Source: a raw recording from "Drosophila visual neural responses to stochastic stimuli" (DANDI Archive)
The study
The authors altered ion channel expression in single cell types of the Drosophila motion-detection circuit, asking how input timing affects speed tuning. T4 (light edges) and T5 (dark edges) are direction-selective neurons.

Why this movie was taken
It is one of many recordings, collected to compare manipulated flies with genetic controls. By its label this is a control: a slo (potassium channel) overexpression transgene with no target cell type. A living female's optic lobe was imaged by two-photon (930 nm); T4/T5 express GCaMP6f, brighter when calcium rises. Left: fluorescence. Right: dF/F against each pixel's 25th percentile in this clip, -64.7% (black) to +548.2% (white), dim pixels damped. The clip covers 0-59.69 s: 195 frames, each averaging 4 raw frames (raw 1-780 of 12762), timed at 13 Hz (series header says 3 Hz, taken as an error). Averaging blurs fast events. Scale and orientation are unknown. The session included sine-wave gratings, but stimuli and their times in this clip are not stored. Stored frames appear motion-corrected; 35 raw frames were moved back, leaving black margins. Jumps, edge signals, horizontal stripes or uniform flicker may be artefacts. No structures are labelled.

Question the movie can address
Does T4/T5 calcium change during this minute, and if so where and when?

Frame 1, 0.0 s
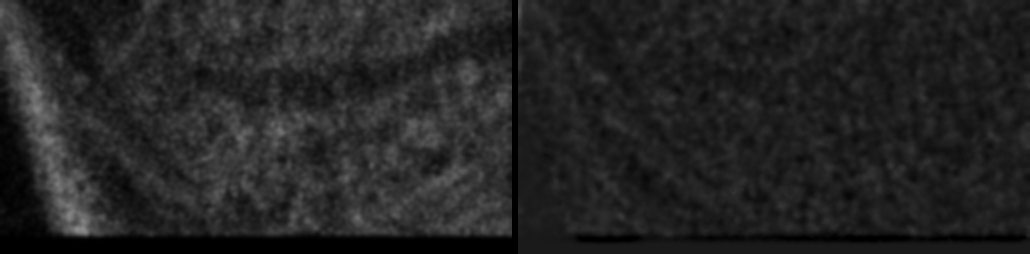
T4 and T5 neurons compute motion direction in the fly's optic lobe. In other work, T4 dendrites in the medulla gather signals about light edges and T5 dendrites in the lobula gather signals about dark edges. Excitatory and inhibitory inputs reach each dendrite with different delays from neighbouring points in visual space, so motion in one direction depolarises the cell most. Calcium then enters, and the axons carry the result to four lobula plate layers, one per preferred direction. GCaMP6f reports that calcium.

The paper asks whether input-cell timing sets the preferred speed; slo encodes a BK-type potassium channel that can speed repolarisation. Here the slo transgene has no target cell type, so this fly should show normal tuning.

At this moment the labelled neurites are near their resting calcium level. They are visible as a broad, textured neuropil crossed by a dimmer curved band, with a denser strip along one edge, yet dF/F is low and grainy throughout, including in the close-up, with no layer or cluster standing out. The curved band may separate neuropil layers, but nothing identifies them. Resting GCaMP fluorescence outlines the processes without showing activity, and whether a stimulus is on is unknown.

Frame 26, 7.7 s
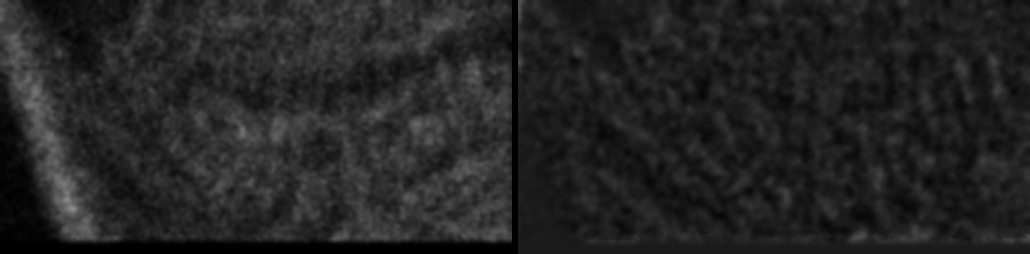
Most T4/T5 neurites stay near their resting calcium level over these eight seconds: no layer or broad patch of neuropil brightens and holds. With full-field motion, many neurons sharing a preferred direction should be driven in turn as the pattern crosses their receptive fields, so strong recruitment of this plane is not evident, though averaging could hide weak or brief responses.

One small, elongated spot below the dim band brightens from about 0.6 s, peaks near 1.5 s at roughly 70% above its baseline, and is almost back to rest by 3.4 s. It could be a slow, small calcium rise in a single neurite or terminal. The tissue drifts slightly over the same seconds, so a process slipping into the imaging plane remains possible.

By 7.7 s, fine light and dark streaks run along neurites on both sides of the band. As the tissue outlines have also shifted slightly, these probably reflect brain movement rather than synchronous firing, and they give no secure evidence of direction-selective activity.

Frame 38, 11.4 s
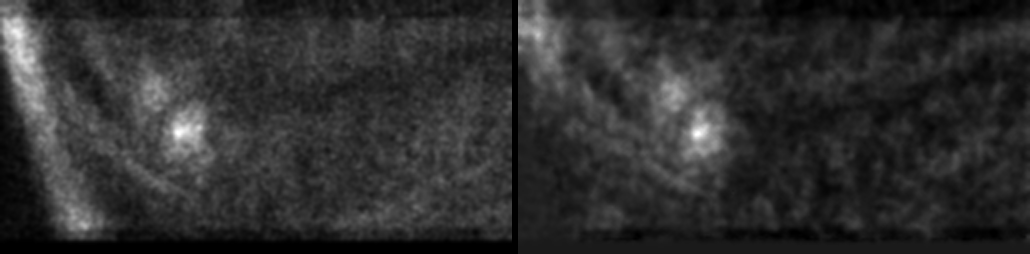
Small groups of T4/T5 processes now brighten strongly while most of the neuropil stays near rest, which fits local calcium entry better than a shared response across the tissue. At 8.9 s, a compact cluster flares below the dim band, far from the dense strip. It is weaker in dF/F by 9.5 s, gives way to a loose row of spots by 10.2 s, and has mostly faded by 10.8 s.

By 11.4 s, two neighbouring patches near the dense strip are bright, having been quiet 0.3 s earlier. The strip itself rises too, but unevenly: its end level with the dim band roughly triples in brightness while its opposite end hardly changes. Calcium is therefore probably entering one stretch of the strip and the nearby patches together, as expected if both hold retinotopic processes serving the same part of the visual field.

The tissue jumps at 8.9 and 11.1–11.4 s. Displacement weakens the outlines, but a similar jump at 8.9 s left the strip far dimmer than now, so movement alone explains this onset poorly. Three other control flies also begin a local rise within about 0.6 s of this moment, which favours a stimulus that all of them saw.

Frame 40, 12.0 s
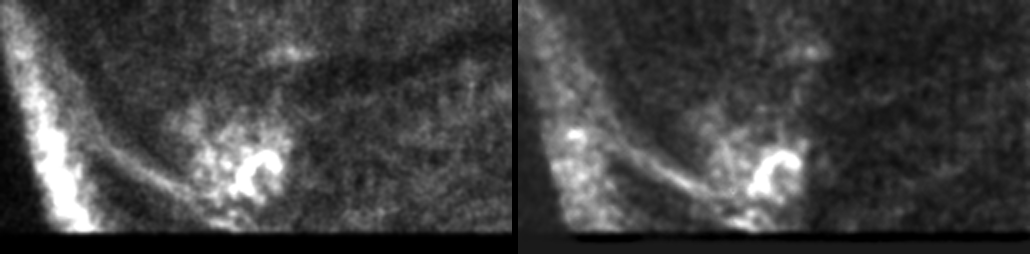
A wave of calcium entry now probably runs through neighbouring T4/T5 processes and along the dense strip at the same time. By 11.7 s the two patches have become a much brighter, lobed cluster, and most of the strip is bright, most strongly at its end level with the dim band. By 12.0 s the lobes have dimmed and a hook-shaped process farther from the strip is brightest, while the strip's peak has moved toward its opposite end. The band-side end, nearly fourfold its resting brightness at 11.7 s, has already lost about half of that rise.

Two structures advancing in order over 0.3 s suit retinotopic processes excited in turn by something crossing the visual field. The strip's layered, continuous form would suit a dendritic layer, T4 in medulla layer 10 or T5 in lobula layer 1 [PMC7240302], but it is not identified. The thin fibre between the strip and the cluster brightens as well and could be axons carrying the signal, though this connection is not shown.

The tissue settles from its jump between 11.4 and 11.7 s, so sharper focus helps reveal the fibre. It does not explain a peak that travels along the strip while the neuropil beyond stays much quieter.

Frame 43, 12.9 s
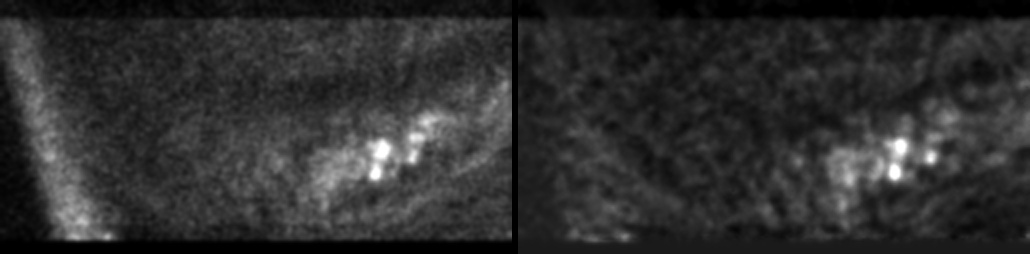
The calcium wave keeps passing through neighbouring T4/T5 processes, moving away from the dense strip. By 12.3 s the hook has given way to three bright groups. By 12.6 s the two nearer the strip have dimmed in place while the farthest has brightened and extended outward. Fine processes around them keep their outlines across that 0.3 s, so a changed focal plane explains this step poorly, and a fade this quick fits GCaMP6f.

The strip finishes its own passage in step: its bright zone reaches the end farthest from the dim band by 12.3 s, fades there by 12.6 s, and is nearly gone by 12.9 s. A moving edge or object crossing neighbouring receptive fields could drive both sheets of processes together. Other control flies show the same outward passage at this moment, two of them with the tissue still, so a shared visual stimulus is likelier than brain movement.

A separate compact group at the neuropil's far edge also flares, about threefold its resting level by 12.6 s. It lies well ahead of the travelling activity, so it probably belongs to other cells or another layer. By 12.9 s the farthest processes form a row of spots, but the tissue has jumped, making that last step less secure.

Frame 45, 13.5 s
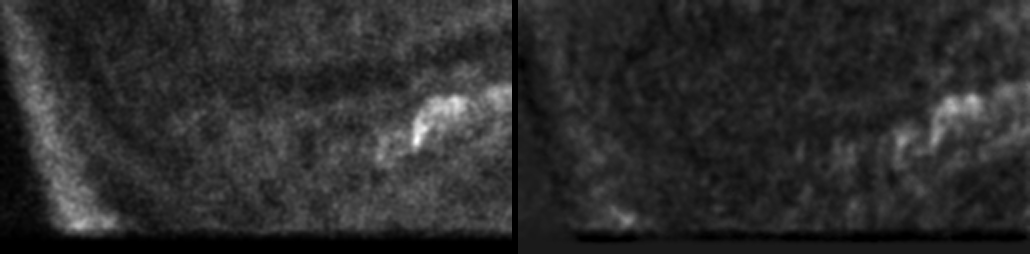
The calcium activity probably keeps passing outward through neighbouring T4/T5 processes, which strengthens the case for a sequential local response. Between 12.9 and 13.2 s the hazy patch nearest the dense strip dims, the paired bright spots give way to a weaker, hollow outline, and the next group outward brightens together with an arched cluster beyond it. The strip and dim band hold their places through this step, so a large sideways jump does not explain it, though a small tilt or depth change could still reshape the spots.

By 13.5 s the inner groups have faded further, the arch persists but is dimmer, and a modest patch appears beyond it at the field's edge. The tissue has shifted by then, so this last drop cannot be assigned to calcium alone. The rest of the neuropil stays near baseline, as expected if a small object or edge drives retinotopic neighbours in turn, but no stimulus record confirms it.

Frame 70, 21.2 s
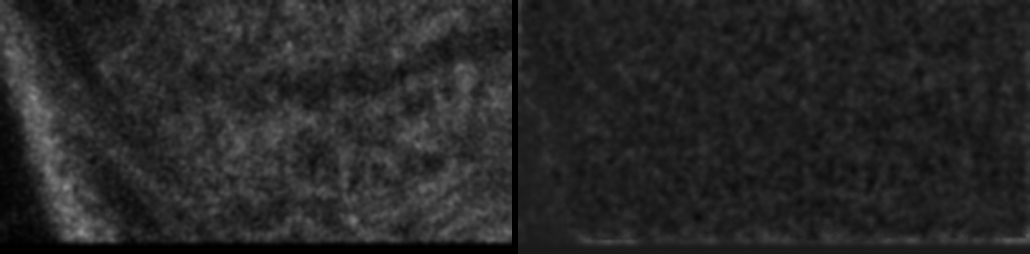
The T4/T5 processes return to rest and stay there, so the local episode has ended. The bright arch has dwindled to a weak patch by 13.8 s and is gone by 14.2 s, while oblique processes deeper in the neuropil and a small spot rise faintly from about 14.2 s and fade by 16 s. From 17.2 to 21.2 s no neurite group stands out in dF/F.

A fade within about 0.6 s is reasonable for GCaMP6f after calcium is cleared. It also happens as the tissue settles back: by 13.8 s the strip and band have nearly regained the place they hold through the later quiet seconds. The dark gap and oblique fibres seen from 14.8 s belong to this resting view, in which similar fibres were already visible near 3 s. Their reappearance therefore marks the end of a displacement rather than a lasting loss of the active processes.

Because the arch faded as the resting view returned, falling calcium is the simpler explanation, though a small depth change could have speeded the loss. The later quiet shows no sustained, grating-like recruitment in this plane.

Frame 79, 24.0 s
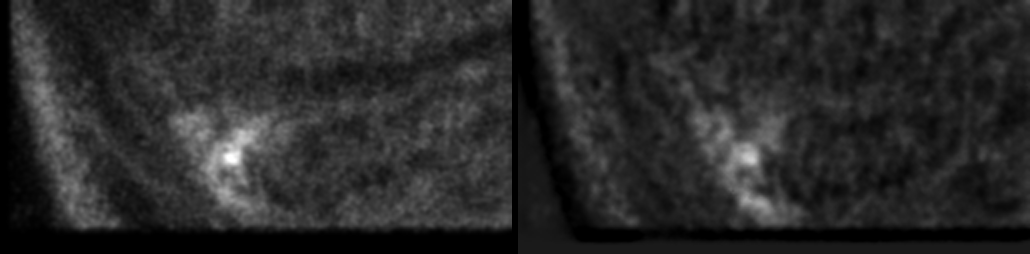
A small group of T4/T5 processes probably undergoes a new calcium rise, again during brain movement. Until 22.2 s the neurites stay near rest. From 22.8 s the tissue shifts, and by 23.4 s it has jumped: a fibre and the dim band gain paired light and dark edges in dF/F, the mark of displacement rather than activity. A faint patch beside the fibre's upper end is less easily dismissed, and by 23.7 s a broad patch has formed there.

By 24.0 s a lobed, branching cluster flares on the side of the fibre away from the dense strip. Its core outshines the strip, and nothing comparably bright lay in this plane at 23.4 s, so sideways movement of resting neurites cannot explain it. Calcium entry or a bright process arriving from another depth could.

The cluster resembles the first episode's onset in the same region, but the dense strip now stays at rest although the tissue jumps just as far. The cells in the strip are therefore probably not driven by this event, unlike the first. Other control flies begin an outward passage at nearly the same time, two with no visible tissue movement, so a shared stimulus is likelier than movement as the cause.

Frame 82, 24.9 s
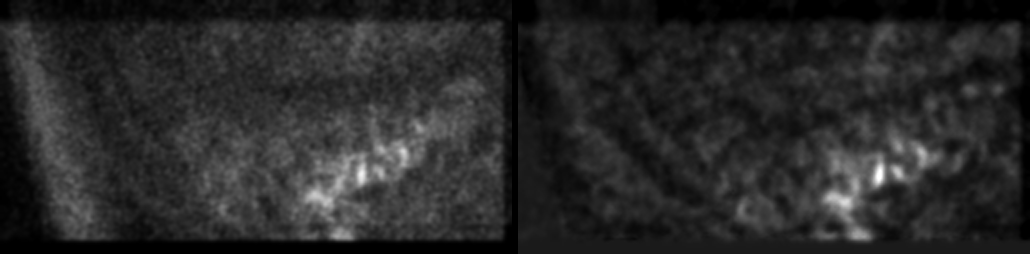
A patch of calcium activity probably moves outward again through neighbouring T4/T5 processes, away from the dense strip and in the same direction as in the first episode. Between 24.0 and 24.3 s the bright core fades into a broader, weaker patch while a small spot appears farther out. The strip and dim band stay nearly in place, so falling calcium in one group and rising calcium in the next explains this step better than a sideways jump. By 24.6 s processes near that spot flare as a compact pair, with fainter puncta beyond them, and by 24.9 s the strongest activity lies in a row farther outward.

The processes active now lie in much the same sheet as in the first episode, at a similar distance from the dim band, and the dense strip again stays silent. A second feature moving the same way, but one the strip's cells do not respond to, could produce this. An edge of opposite contrast is one candidate, since T4 responds to light edges and T5 to dark edges. Other control flies show the same outward passage now, which argues for a visual stimulus. The tissue jumps by 24.9 s and the dim band weakens, so the last step is least secure.

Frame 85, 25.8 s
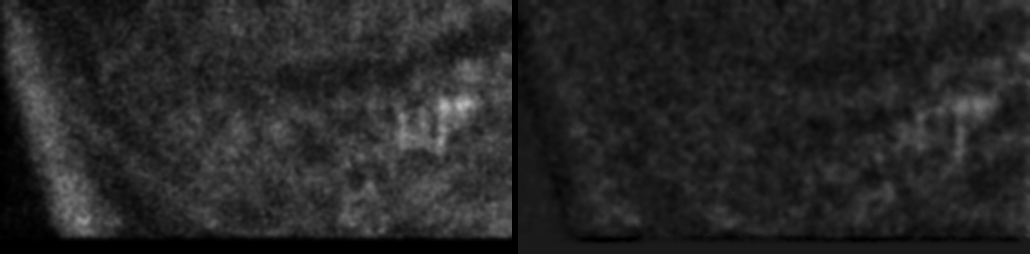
The calcium activity probably finishes its outward passage through neighbouring T4/T5 processes, the inner groups falling quiet before the outer ones. By 25.2 s the innermost patch has dimmed while the row of spots beyond it stays bright and its outer end strengthens. By 25.5 s the same spots are recognisable in place but much weaker, and a broader patch farther out now carries most of the signal. By 25.8 s the row is nearly gone, leaving a modest, comb-like group of processes near where the arch ended the first episode.

Both episodes follow a similar path, each lasting roughly 2 s, which favours a recurring local stimulus driving retinotopic neighbours in turn. The brain moves throughout, however: the fibre gains paired light and dark edges at 25.2 s, and the blurred outlines at 25.5 s exaggerate the fade. The dim band is distinct again by 25.8 s, yet the spots have not returned, so blur alone does not explain their loss; a depth change still could.

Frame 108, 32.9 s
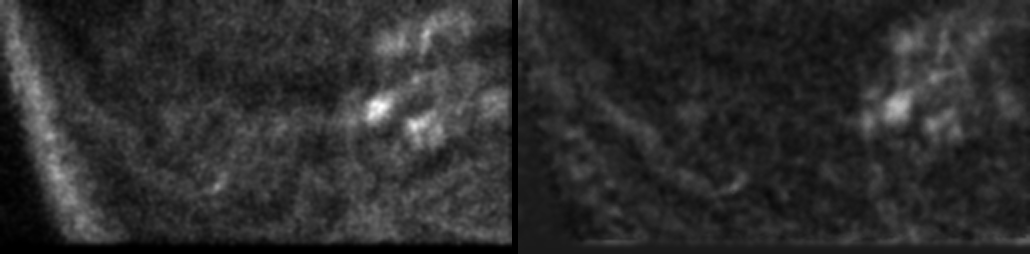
A third local calcium rise begins in T4/T5 processes at 32.6 s, after several seconds near rest. The comb-like group that ended the last episode has lost its strong signal by 27.1 s, and at 28.3 s the same upright process is faintly recognisable in place. That return favours falling calcium over the depth loss I left open at 25.8 s. No group brightens and holds through 31.7 s; the sharper fibre at 30.5 s probably reflects movement.

Faint streaks far from the dense strip stand out at 32.3 s, and at 32.6 s processes on both sides of the dim band flare there while nothing rises nearer the strip. By 32.9 s several compact clusters are bright together, the strongest one slightly nearer the strip. This episode therefore starts at the outer end, where the earlier ones finished, without an inner phase before it. One stimulus might be exciting processes in two neuropil layers, though neither is identified.

The dim band blurs and the fibre gains a bright hook, so depth change contributes. However, other control flies begin an episode at the outer side of their neuropil within about 0.6 s of this one, so the onset probably belongs to a shared visual stimulus.

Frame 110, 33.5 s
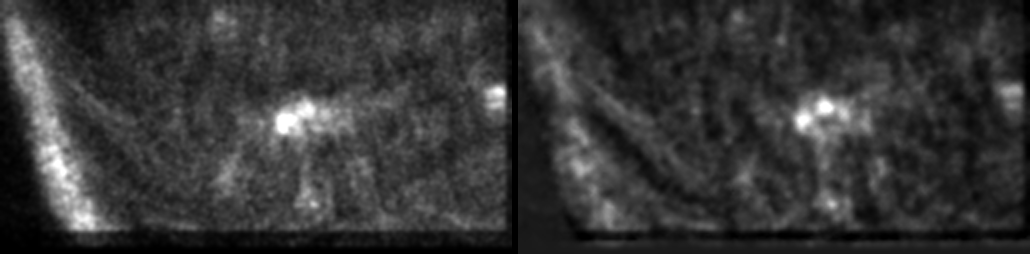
The calcium activity now passes inward through neighbouring T4/T5 processes, toward the dense strip and opposite to the first two episodes. At 32.9 s the strongest cluster lies far out. By 33.2 s a row of spots nearer the strip dominates, and by 33.5 s its outer end has faded while two groups at its inner end, previously weak, are brightest. The rod-like and looped processes below hold their places through that last step, so sideways displacement explains it poorly.

The inward activity does not retrace the outward path. It runs close along the near edge of the dim band, whereas the first two episodes passed deeper in the neuropil. Each lobula plate layer receives axons of one T4/T5 subtype with one preferred direction [PMC7240302], so two neighbouring sheets carrying opposite sweeps would suit axon terminals in two layers. The layers are not identified here.

The dense strip, silent in the second episode, roughly doubles in brightness along most of its length by 33.2–33.5 s. Depth change still contributes, since fine neurites sharpen at 33.2 s and then soften. A separate group at the field's far edge stays bright, so one moving source may not account for everything.

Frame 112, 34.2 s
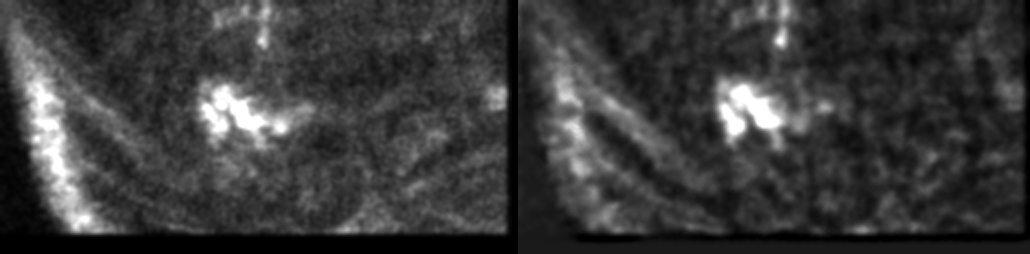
Calcium activity continues inward through neighbouring T4/T5 processes, toward the dense strip. By 33.8 s a lobed, V-shaped group that was quiet at 33.5 s flares beside the two earlier groups, which remain bright. By 34.2 s further processes nearer the strip are strongly active, while the outermost of the earlier spots dims almost exactly in place. Recruitment ahead and decay behind at fixed positions supports sequential excitation of retinotopic neighbours over one bright object sliding sideways, and strengthens the reversed direction.

The dense strip carries the reversal as well. Its brightest zone lies in the half away from the dim band at 33.8 s and has moved to its middle by 34.2 s, opposite to its course in the first episode. Two sheets of processes running backward together is hard to produce by a change of focus, and fits a feature crossing the visual field the other way.

A separate upright process, apparently across the dim band, also brightens in place through both steps, so another layer may be driven too. The group at the field's far edge weakens by 34.2 s. The tissue is displaced from its resting position throughout, so a depth change may still alter the size of these signals.

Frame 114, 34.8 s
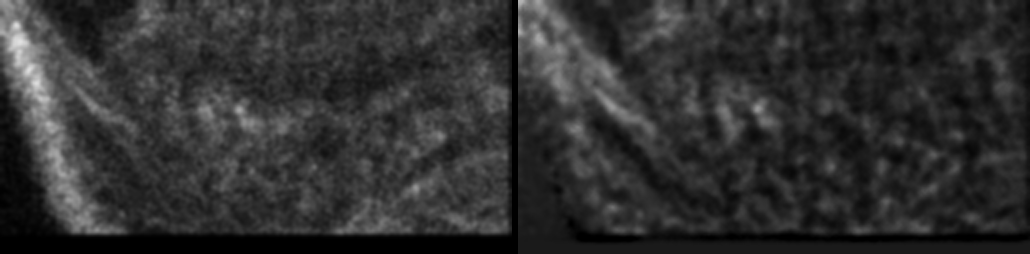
The active T4/T5 processes of the neuropil fall back toward rest within about 0.6 s, ending the third episode there after roughly 2 s, like the first two. By 34.5 s the V-shaped group is much weaker, but both of its arms keep their shape and place, and by 34.8 s faint remnants still mark them. Fading in place fits the end of excitatory drive, with calcium cleared and GCaMP6f releasing it, better than processes sliding sideways out of view.

The strip is not finished. At 34.5 and 34.8 s its end level with the dim band is at its brightest of the episode, nearly three times its resting level, while its opposite end fades. The wave along the strip thus probably completes its reversed passage just as the neuropil falls quiet, and the fibre beside that end brightens with it.

Inward recruitment in the neuropil has nearly stopped: only a faint upright process, slightly nearer the dense strip, appears at 34.5 s, and it never flares. The separate process apparently across the dim band fades over the same steps, as does the weak group at the field's far edge. Outlines soften by 34.8 s, so movement may exaggerate part of the fade.

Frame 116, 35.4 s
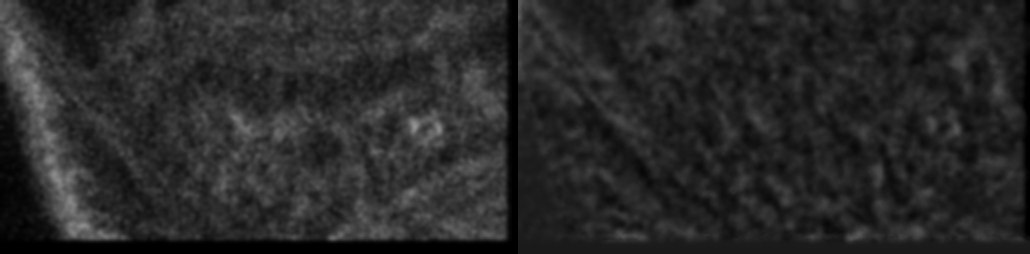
The T4/T5 processes settle back to rest, completing the decline of the third episode. The V-shaped group's arms fade to faint traces in dF/F by 35.1 s and are almost at baseline by 35.4 s, yet a small process at that site is still visible in raw fluorescence. Its continued presence suggests that at least part of the group is still in the imaging plane and has lost its calcium signal, rather than all of it having slipped out of view.

The dense strip dims over the same 0.6 s, from about 90% to 30% above rest on average, its end level with the dim band being the last to fall. That ordered decline fits calcium clearing behind a wave that has passed along the strip. The fibre also changes from a short, sharp segment to a longer, fainter line, so a small depth change probably adds to its fading.

Farther out, a small ring-like group becomes clearer in fluorescence by 35.4 s but rises only weakly in dF/F. It is probably resting neurites coming into focus, and gives no secure sign of a new episode.

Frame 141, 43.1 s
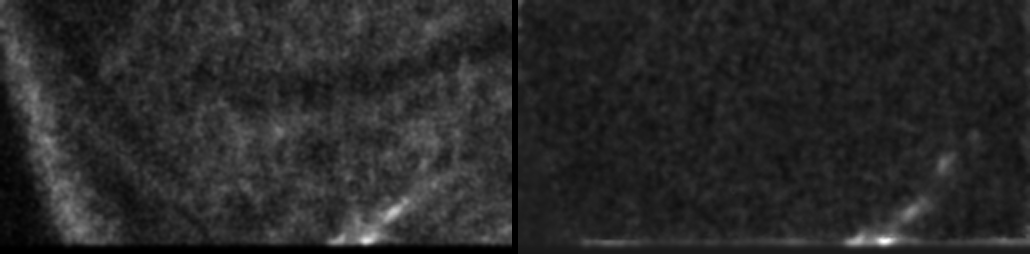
Two local calcium rises probably occur in T4/T5 processes here, both slower than the earlier hand-offs. The ring-like group stays weak through 36.3 s, then fills into a round, lobed cluster at 36.6 s and holds about twice its resting brightness from 36.9 to 37.5 s, joined by a patch farther out and upright processes deeper in the neuropil. The cluster is back at baseline by 38.8 s, while one upright process lingers until about 39 s. The strip and band barely move through this rise and fall, so focus explains it poorly.

After a quiet second or so, an oblique process brightens from 41.2 s, with a small spot in line beyond it. It reaches about twice its resting level by 42.2 s and holds it through 43.1 s. The process could be one neurite or a bundle of axons; continued drive or repeated brief events would both fit a plateau longer than a single brief GCaMP6f transient. The strip and dim band stay put, so displacement is unlikely, though the brightest part meets the edge of the view and cannot be followed to its source. The rest of the neuropil stays near rest.

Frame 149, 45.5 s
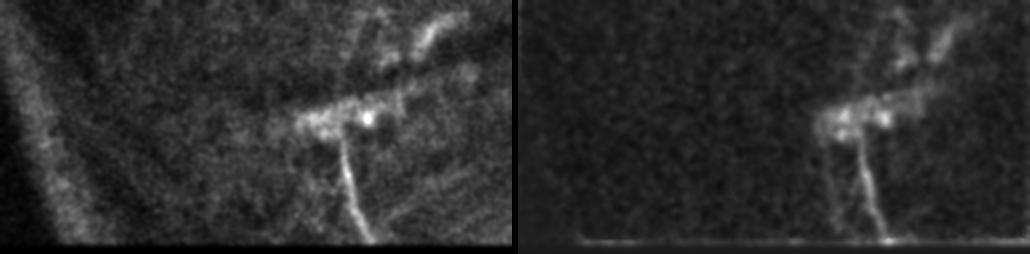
A fourth strong local calcium rise begins in T4/T5 processes on both sides of the dim band, and it spreads inward, as in the third episode. The oblique process from the earlier event declines slowly in place, still about half as bright again as at rest at 44.6 s. At 44.9 s a patch flares beyond the band, with fainter processes along the near edge. By 45.2 s the far-side signal has more than tripled its resting level and the near-edge row is spreading. By 45.5 s the far-side patches have weakened by half, while the row is brighter and longer at its end nearer the dense strip.

A thin neurite meeting this row brightens at almost the same position over that last 0.3 s, and a weaker parallel one appears in dF/F. Calcium may therefore be rising in a neurite and the branches it supplies, though their connection is not proven. The row follows the same near edge of the band as in the third episode, which suggests a layer of arbors devoted to this direction, perhaps axon terminals.

The strip and band stay put and the strip stays silent, so focus explains this poorly. Other control flies begin an inward passage within about 0.6 s, favouring a shared stimulus.

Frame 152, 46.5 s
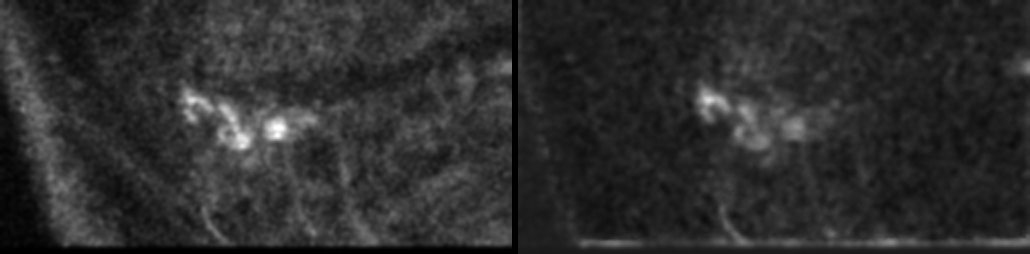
The excitation passes inward from one T4/T5 neurite and its arbor to the next, the clearest sequence so far. The first neurite is brightest at 45.5 s and then dims. Its weaker parallel neighbour brightens at 45.8 s as the arbor above it flares, then fades by 46.5 s, when part of a third neurite lights up beneath lobed branches nearer the dense strip. Traces of the earlier neurites remain in place as they dim, and the strip and dim band hold position, so sideways movement or a depth shift alone explains this order poorly.

Each pairing probably reflects calcium rising throughout one cell, or a small group of cells, serving one point in visual space. A moving edge or object could drive them in turn. Across the band, fainter processes brighten progressively inward too, supporting one stimulus driving two layers. The arbors may be dendrites or terminals, and no stimulus is recorded.

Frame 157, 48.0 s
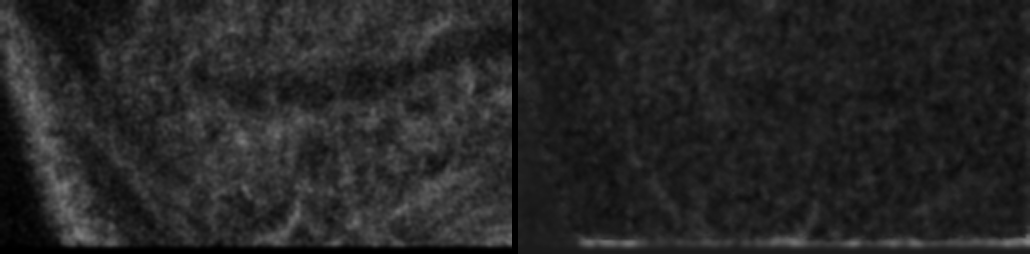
The excitation takes its last inward steps through neighbouring T4/T5 neurites, then this part of the circuit returns to rest, ending the fourth episode after about 2.5 s. By 46.8 s the outermost arbor has faded, while the hooked branches nearer the dense strip stay bright and new puncta flare around and beyond the dim band's inner end. By 47.1 s those hooked branches are nearly quiet, and upright processes past the band carry the signal.

An oblique fibre nearer the strip than the earlier neurites brightens from 46.8 to 47.1 s, extending their order. It then dims almost in place by 47.4 s, as expected when calcium is cleared.

The activity beyond the band outlasts that along its near edge. One stimulus could drive two layers with a lag, or the activity could pass through linked arbors curving around the band's end; their connections are unresolved. The strip and band hold position, but fine processes change shape, so depth shifts may contribute. By 48.0 s only faint traces remain.

